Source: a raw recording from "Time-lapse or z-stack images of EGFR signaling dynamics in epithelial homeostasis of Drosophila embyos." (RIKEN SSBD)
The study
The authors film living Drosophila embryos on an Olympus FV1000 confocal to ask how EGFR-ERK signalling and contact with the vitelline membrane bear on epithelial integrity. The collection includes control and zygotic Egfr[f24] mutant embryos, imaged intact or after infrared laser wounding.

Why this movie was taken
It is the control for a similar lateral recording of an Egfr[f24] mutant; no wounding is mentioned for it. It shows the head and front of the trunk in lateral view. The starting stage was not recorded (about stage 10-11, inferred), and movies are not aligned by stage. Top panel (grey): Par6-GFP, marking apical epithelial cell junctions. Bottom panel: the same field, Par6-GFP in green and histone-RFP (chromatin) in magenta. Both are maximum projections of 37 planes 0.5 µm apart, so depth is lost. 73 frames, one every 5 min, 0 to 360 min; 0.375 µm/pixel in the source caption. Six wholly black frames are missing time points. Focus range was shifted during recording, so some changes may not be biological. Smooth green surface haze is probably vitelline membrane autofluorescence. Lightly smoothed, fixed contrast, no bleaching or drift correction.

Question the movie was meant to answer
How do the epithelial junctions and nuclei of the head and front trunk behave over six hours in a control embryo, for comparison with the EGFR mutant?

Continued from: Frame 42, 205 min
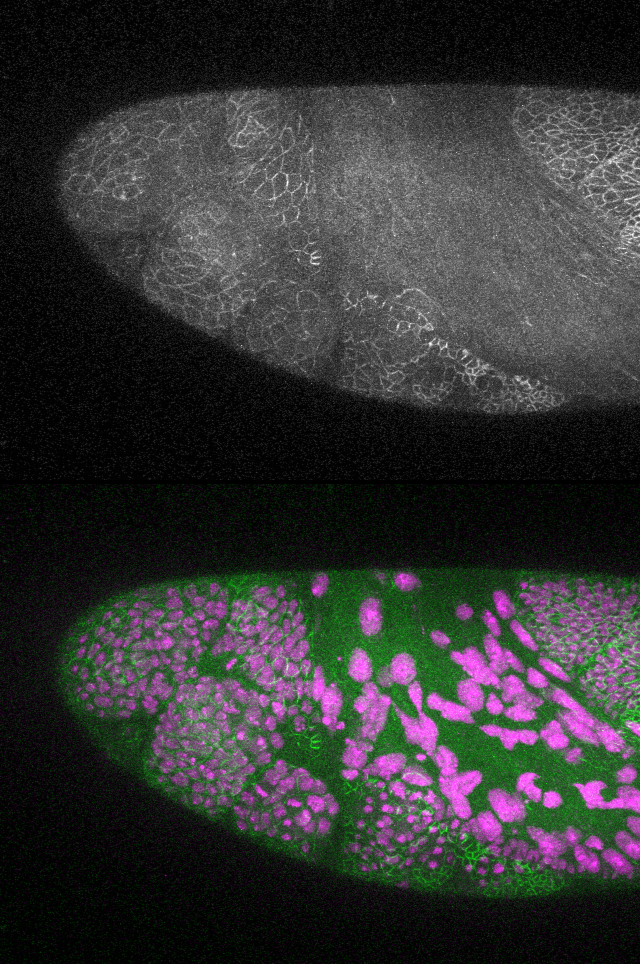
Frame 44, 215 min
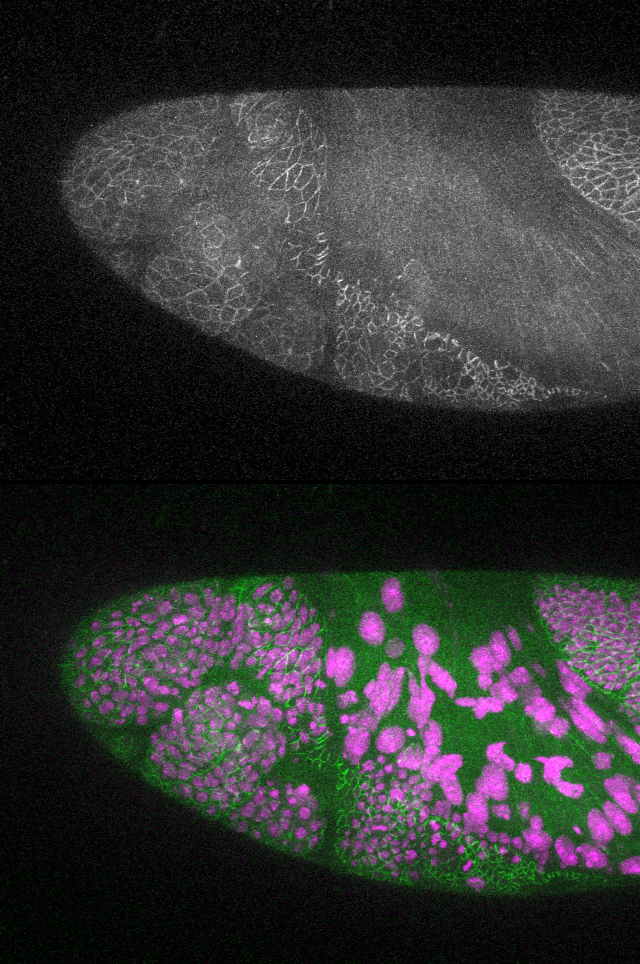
The ectoderm proves to be joined across the grooves, which weakens the rupture alternative at 205 min. The isolated cluster of small Par6-outlined apices gains neighbours at 210 min, and by 215 min a nearly continuous string links the dorsal head to the lobe behind the second groove. Those junctions had probably been hidden by infolding or depth.

That lobe's dorsal edge straightens from an arched dome into a bright row of small cells against the amnioserosa, extending rearward as a thin file. Such alignment could reflect tension along the tissue boundary, though rolling may expose it. Compact masses and short bars of chromatin show division there is unfinished.

The germ-band tip keeps withdrawing while large, irregular chromatin masses drift headward with their forked and hooked shapes largely intact. This fits retraction accompanied by yolk displacement, so many of these masses are probably yolk nuclei rather than the amnioserosa nuclei I first proposed. The spindle-shaped nuclei hugging the tip may still be amnioserosa.

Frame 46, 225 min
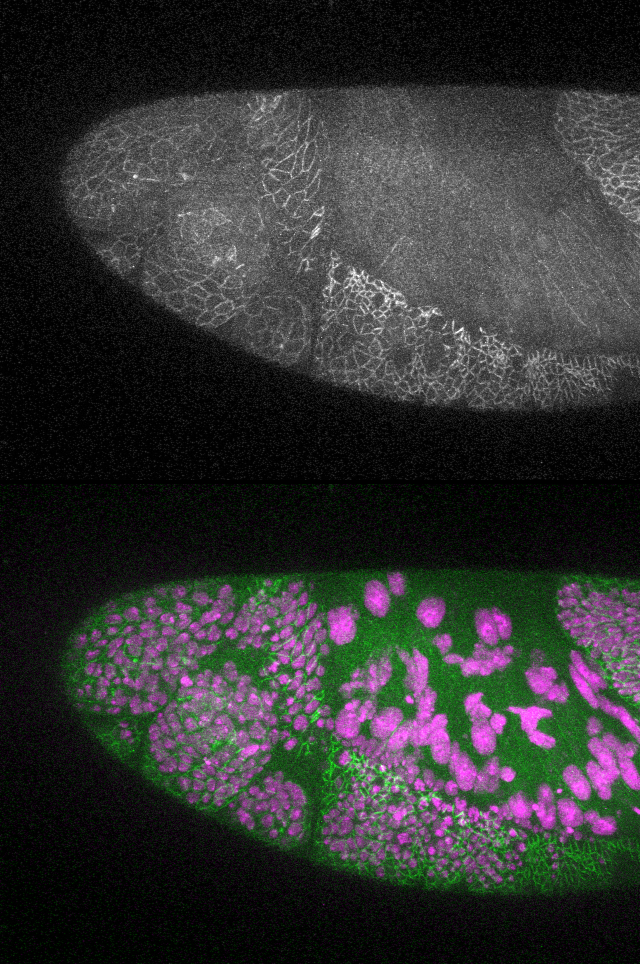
The trunk ectoderm is shifting dorsally as the probable germ band keeps retracting. Behind the second groove, the third lobe's whole dorsal edge moves toward the amnioserosa, and a strip barely visible at 215 min becomes a broad band of narrow apices, many elongated dorsoventrally. These cells may be stretched by the moving tissue or seen obliquely. The hooked yolk mass moves dorsally too, so rolling probably contributes; the head shifts much less, however, and the germ-band tip's front border withdraws rearward, so rolling alone is insufficient.

Division in the third lobe appears to be ending: bars are scarcer and small, separate nuclei now predominate within a finer, more continuous Par6 mesh. At the dorsal margin just behind it, however, a row of cells holds ragged, condensed chromatin, probably cells entering mitosis later than their ventral neighbours; Par6 is patchy around them.

Ahead of it, the second lobe rounds into a dome with curved Par6 outlines, leaving a clearer groove behind. Junctions persist on both sides, with no clear breach.

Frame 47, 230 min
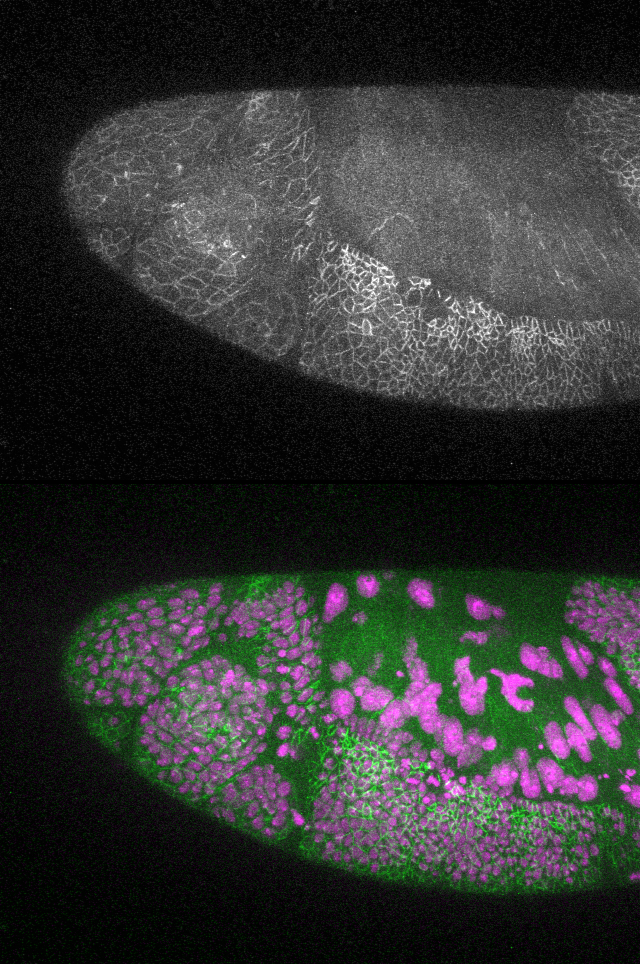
A late group of trunk cells is dividing at the dorsal margin, just behind the third lobe. The condensed row of 225 min now holds short bars and chromosome masses with uneven, arm-like outlines, inside dark, Par6-poor areas like those around earlier dividing cells. Mitosis explains them better than death. Elsewhere few bars remain, so division in the third lobe itself seems largely over.

The trunk ectoderm keeps moving toward the amnioserosa, by roughly 7-12 µm in 5 min, and presses slightly headward, while the probable germ-band tip withdraws rearward. These opposing movements still favour retraction, although the hooked yolk mass rises dorsally at least as far, about 13 µm, so embryo rolling probably explains much of the dorsal shift.

Beneath the narrow apices that appeared at 225 min, rows of small round nuclei have come into view and the Par6 mesh is broader and more even. That strip was therefore probably ectoderm seen obliquely at its edge, which weakens the idea of stretching, though its dorsalmost cells remain narrow.

Between tip and trunk, several large nuclei lie long and parallel, roughly along faint Par6 lines. These may be stretched amnioserosa nuclei rather than yolk nuclei. A few compact bodies in the groove ahead of the third lobe remain ambiguous: dying cells or haemocytes.

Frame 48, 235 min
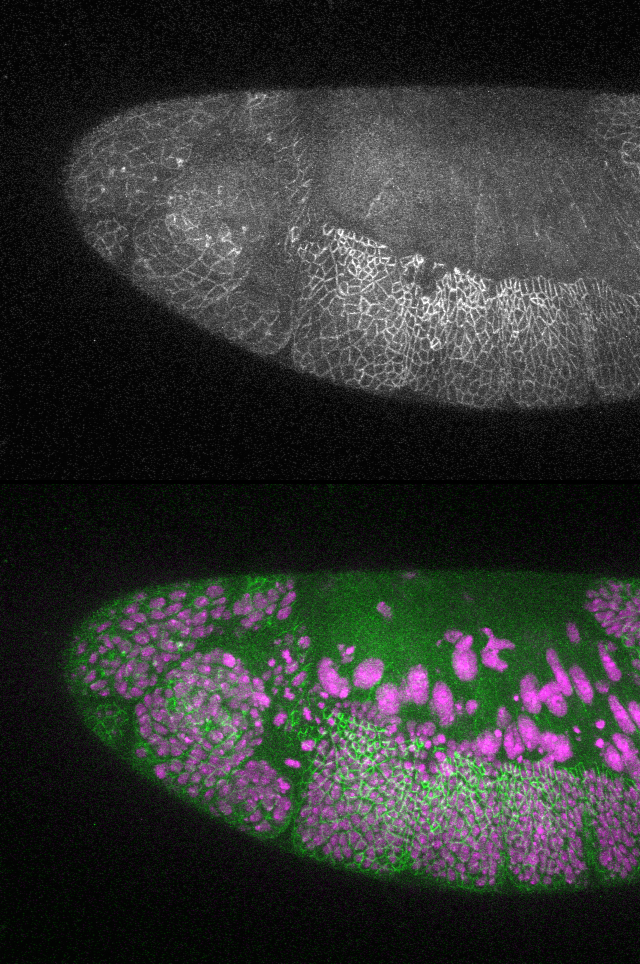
The trunk ectoderm is now visibly divided into segment-wide blocks. As it moves farther toward the amnioserosa, two or three transverse grooves separate units of similar width behind the head-trunk boundary, with joined Par6 outlines on either side and mostly small, round interphase nuclei. In the rearward blocks many apices are narrow and elongated dorsoventrally even well inside the sheet. I was therefore too quick to dismiss stretching at 230 min, though tilt still contributes at the dorsal edge.

The germ-band tip withdraws again, and the long parallel nuclei between it and the trunk shift headward and dorsally. In other work, retraction requires the amnioserosa, whose cells contact the tail end and pull on the germ band (PMC9574642). Rolling adds to the dorsal shift: several large dorsal nuclei and much of the elongated dorsal head mesh leave view together.

The late-dividing group at the dorsal margin has passed through mitosis: its bars are replaced by small, round, dense nuclei, probably daughters, and Par6 still leaves a small gap among them. New junctions have probably not yet closed over the site, and no spreading breach appears.

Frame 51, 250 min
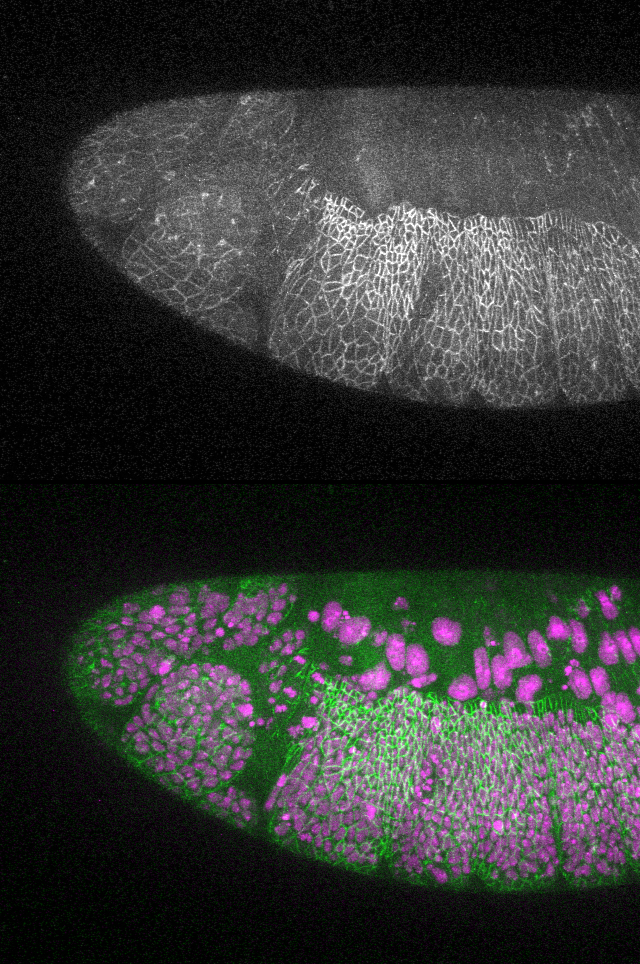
The trunk ectoderm advances dorsally by roughly 10-13 µm per 5 min through 245 min over most of its length, then nearly pauses by 250 min. The germ-band tip has left view by 245 min, consistent with continued retraction. The large dorsal nuclei rise with the ectoderm early on, so rolling still contributes; it cannot readily explain the long, dorsoventrally aligned apices now extending across whole segments behind the third lobe. Those cells are probably stretching, while ventral apices in the third lobe stay broad. The second gnathal lobe meanwhile shrinks toward the ventral margin, opposite to the trunk's movement, so it is probably shifting ventrally in its own right.

Along the amnioserosa, narrow cells form a more even, comb-like row. The Par6 gap noted at 235 min is replaced by continuous mesh from 240 min, arguing against a lasting breach. By 245-250 min another small group divides in a Par6-poor patch behind the third lobe: rod-like chromatin at 245 min and compact, often paired masses at 250 min fit metaphase and separating chromosomes. Weak outlines are expected around rounded mitotic cells, and joined cells border the patch.

Most trunk nuclei remain in interphase elsewhere. The persistent large, smooth oval nuclei probably include amnioserosa, though yolk nuclei remain possible.

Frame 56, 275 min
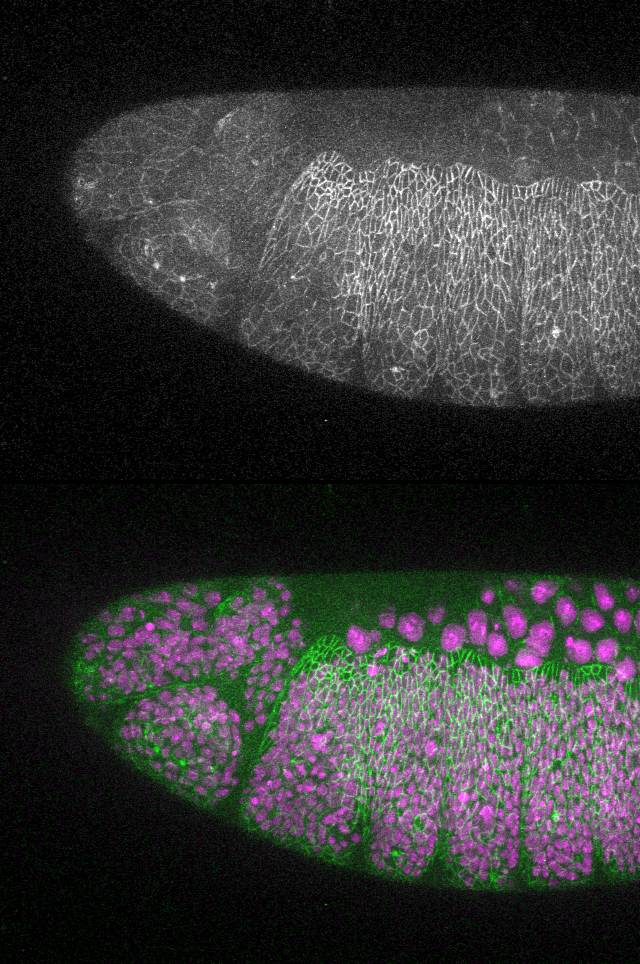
The trunk ectoderm keeps advancing dorsally and slightly headward, carrying its segment grooves with it. Elongated apices now extend from the dorsal margin deep into each block, including the flank of the third lobe, while ventral apices stay broader. The probable stretching is therefore graded, although tilt and rolling still contribute.

The small dividing group behind the third lobe finishes: one bar remains at 255 min, only small round nuclei at 260 min, and continuous mesh covers the Par6-poor patch by 265-270 min. Daughter cells have probably rebuilt full junctions within about 15 min, so the sheet stays sealed. Other compact bodies gather ventrally in the third lobe and could be dying cells or haemocytes. The second gnathal lobe disappears at the ventral margin by 265 min, leaving the first lobe directly ahead of the third.

Dorsally, large nuclei become rounder and more evenly spaced, and faint, broad Par6 polygons surface among them by 275 min. This favours amnioserosa relaxing from a stretched shape, and weakens my 215 min yolk reading for many of these nuclei. Persistent Par6 foci mark a few points in the trunk blocks and several in the first head lobe; they may report local apical constriction or clustered sensory-organ apices.

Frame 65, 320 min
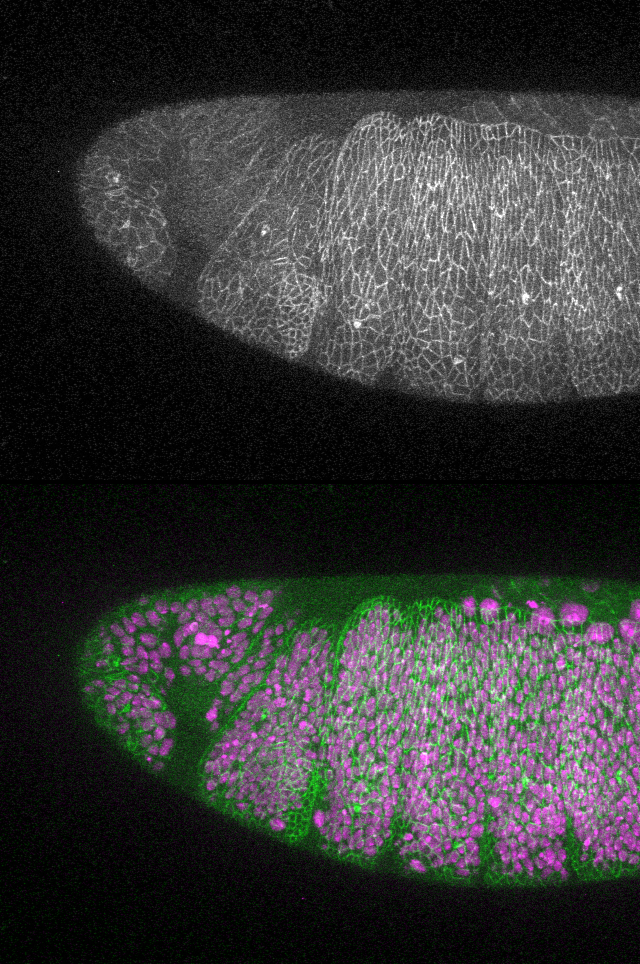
The trunk ectoderm keeps spreading dorsally until about 300 min, then nearly holds position, while its segments continue sliding headward. Long, narrow apices now fill most of each block's flank, and many nuclei align with them, so the stretching is probably real; ventral apices stay broader. Large, probable amnioserosa nuclei dwindle to roughly one row along the margin. Rolling could hide them; early dorsal closure is possible, but no amnioserosa contraction is demonstrated.

The head remodels more sharply: its ventral lobe shifts toward the tip and narrows from about 305 min, and a wedge low in both markers opens behind it, widest by 320 min. Large, bright chromatin clumps appear in the dorsal head from 285 min, and compact ones beside the cleft from about 310 min. They could be dying cells, perhaps engulfed, or haemocytes. Recession is likelier than a tear, but the cleft's floor is unresolved. Behind the third lobe, small, joined apices line a deepening groove.

Par6 foci now recur at similar lateral levels in several trunk blocks, suggesting segmentally patterned constriction, small pits or sensory organs rather than one isolated event.

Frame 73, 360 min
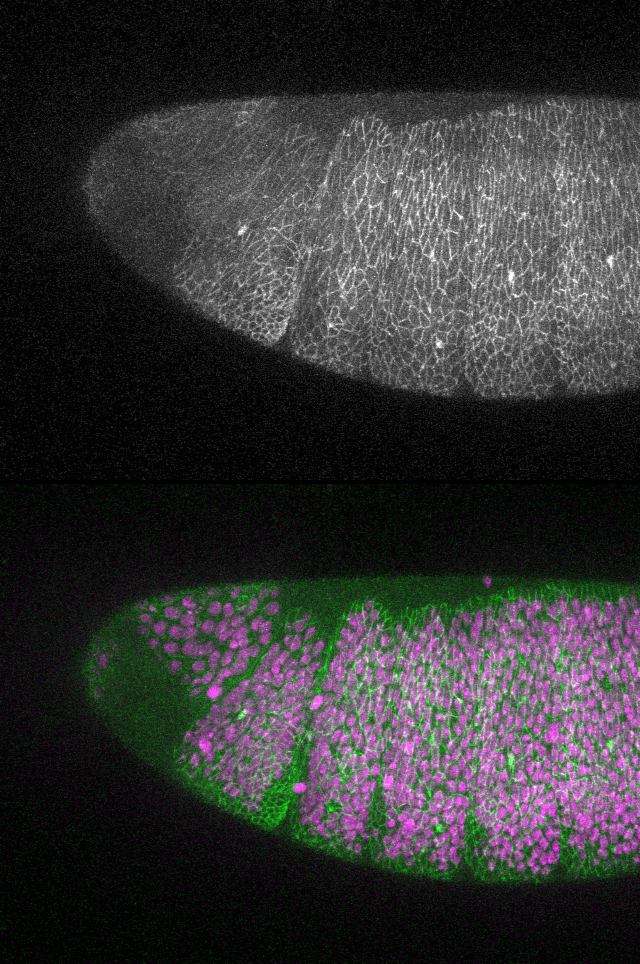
The head is probably beginning to involute. Its ventral tip lobe narrows through 345 min and is almost lost by 360 min, while the surface haze stays; the next lobe slides headward into the widening area low in both markers. That steady sequence supports tissue sinking inward over a tear, although depth below the imaged stack hides its floor.

The trunk ectoderm resumes its dorsal advance, fastest toward the rear, where by 360 min its narrow-celled edge reaches the visible outline and the large amnioserosa nuclei are gone from that margin. This fits dorsal closure plus rolling; the opposing flank is not seen. Flank apices stay elongated from front to rear, so the stretch built up during the earlier advance is being held rather than clearly relaxing.

Compact chromatin bodies in the clefts and grooves change places between frames, which favours migrating haemocytes over fixed dying cells. The Par6 foci travel with their segments, so they are stable local features, possibly small pits or sensory organs. No breach spreads through the trunk mesh.

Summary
Junctions marked by Par6 keep the embryo's outer epithelium joined while its cells divide, fold and change shape. Local groups divided at different times: ventral trunk cells mostly within the first 30 min, the anterior trunk from about 65 to 105 min, and trunk cells behind the second gnathal lobe from 165 min, with condensed chromatin spreading rearward by 180 min. Two small late groups divided at the dorsal margin at 225-230 min and behind the third lobe at 245-255 min, when most other nuclei were in interphase. Grooves cut the anterior ectoderm into probable gnathal lobes from 115-135 min, and segment-wide trunk blocks were clear by 235 min.

From about 200 min the probable germ-band tip withdrew rearward, leaving view by 245 min, while trunk ectoderm advanced dorsally, by roughly 10-13 µm per 5 min at 235-245 min. Its flank cells became long and narrow dorsoventrally, probably by stretching as the germ band retracted and perhaps as dorsal closure began. The second gnathal lobe disappeared ventrally by 265 min; the remaining ventral head lobe narrowed from about 305 min and was almost lost by 360 min, consistent with early head involution. Embryo rolling contributed to many of these shifts.

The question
This movie answers partly. Junctions in this control remained continuous wherever they were resolved: Par6 outlined enlarged dividing cells at 75-105 min, reappeared across the groove at 215 min, and formed closed mesh over the trunk through 360 min. Par6-poor gaps at 235 and 245-250 min lay where cells were dividing or had just divided, and mesh covered them within about 5 and 20 min. Nuclei passed through local mitoses into widespread interphase, and compact chromatin bodies stayed few.

Faint Par6 at 195 min and the head cleft at 320-360 min cannot be judged, because rolling, focus and depth limit them. In the companion Egfr mutant recording, no comparable trunk Par6 mesh is visible by about 165 min and scattered round chromatin bodies predominate. The two recordings are not aligned by stage and each shows one embryo, so this contrast is suggestive only, and cell death was not measured.

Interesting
First, Par6 foci recur at similar lateral levels in several trunk blocks and travel with them from 275 to 360 min; others mark the first head lobe from about 235 min. They could be closing tracheal openings or other small pits, or clustered apices of sensory organs. I am fairly sure they repeat, but unsure of their identity; tracheal or sensory markers and unprojected depth sections would decide.

Second, flank apices lengthen dorsoventrally while ventral ones stay broader, and the elongation persists to 360 min. This suggests graded pulling or locally controlled shape change. I am moderately confident despite tilt; cell tracking with curvature correction, then laser cuts to the amnioserosa, would separate these.

Third, gaps in Par6 over late-dividing cells close soon after their chromosomes separate, whereas other compact chromatin bodies wander along clefts and grooves at 320-360 min. The first probably reflects junctions weakening and re-forming through division; the second could be haemocytes. I am fairly confident of the divisions and unsure of the wandering cells; a membrane marker with a haemocyte marker and a live caspase reporter, compared with Egfr mutants, would test both.

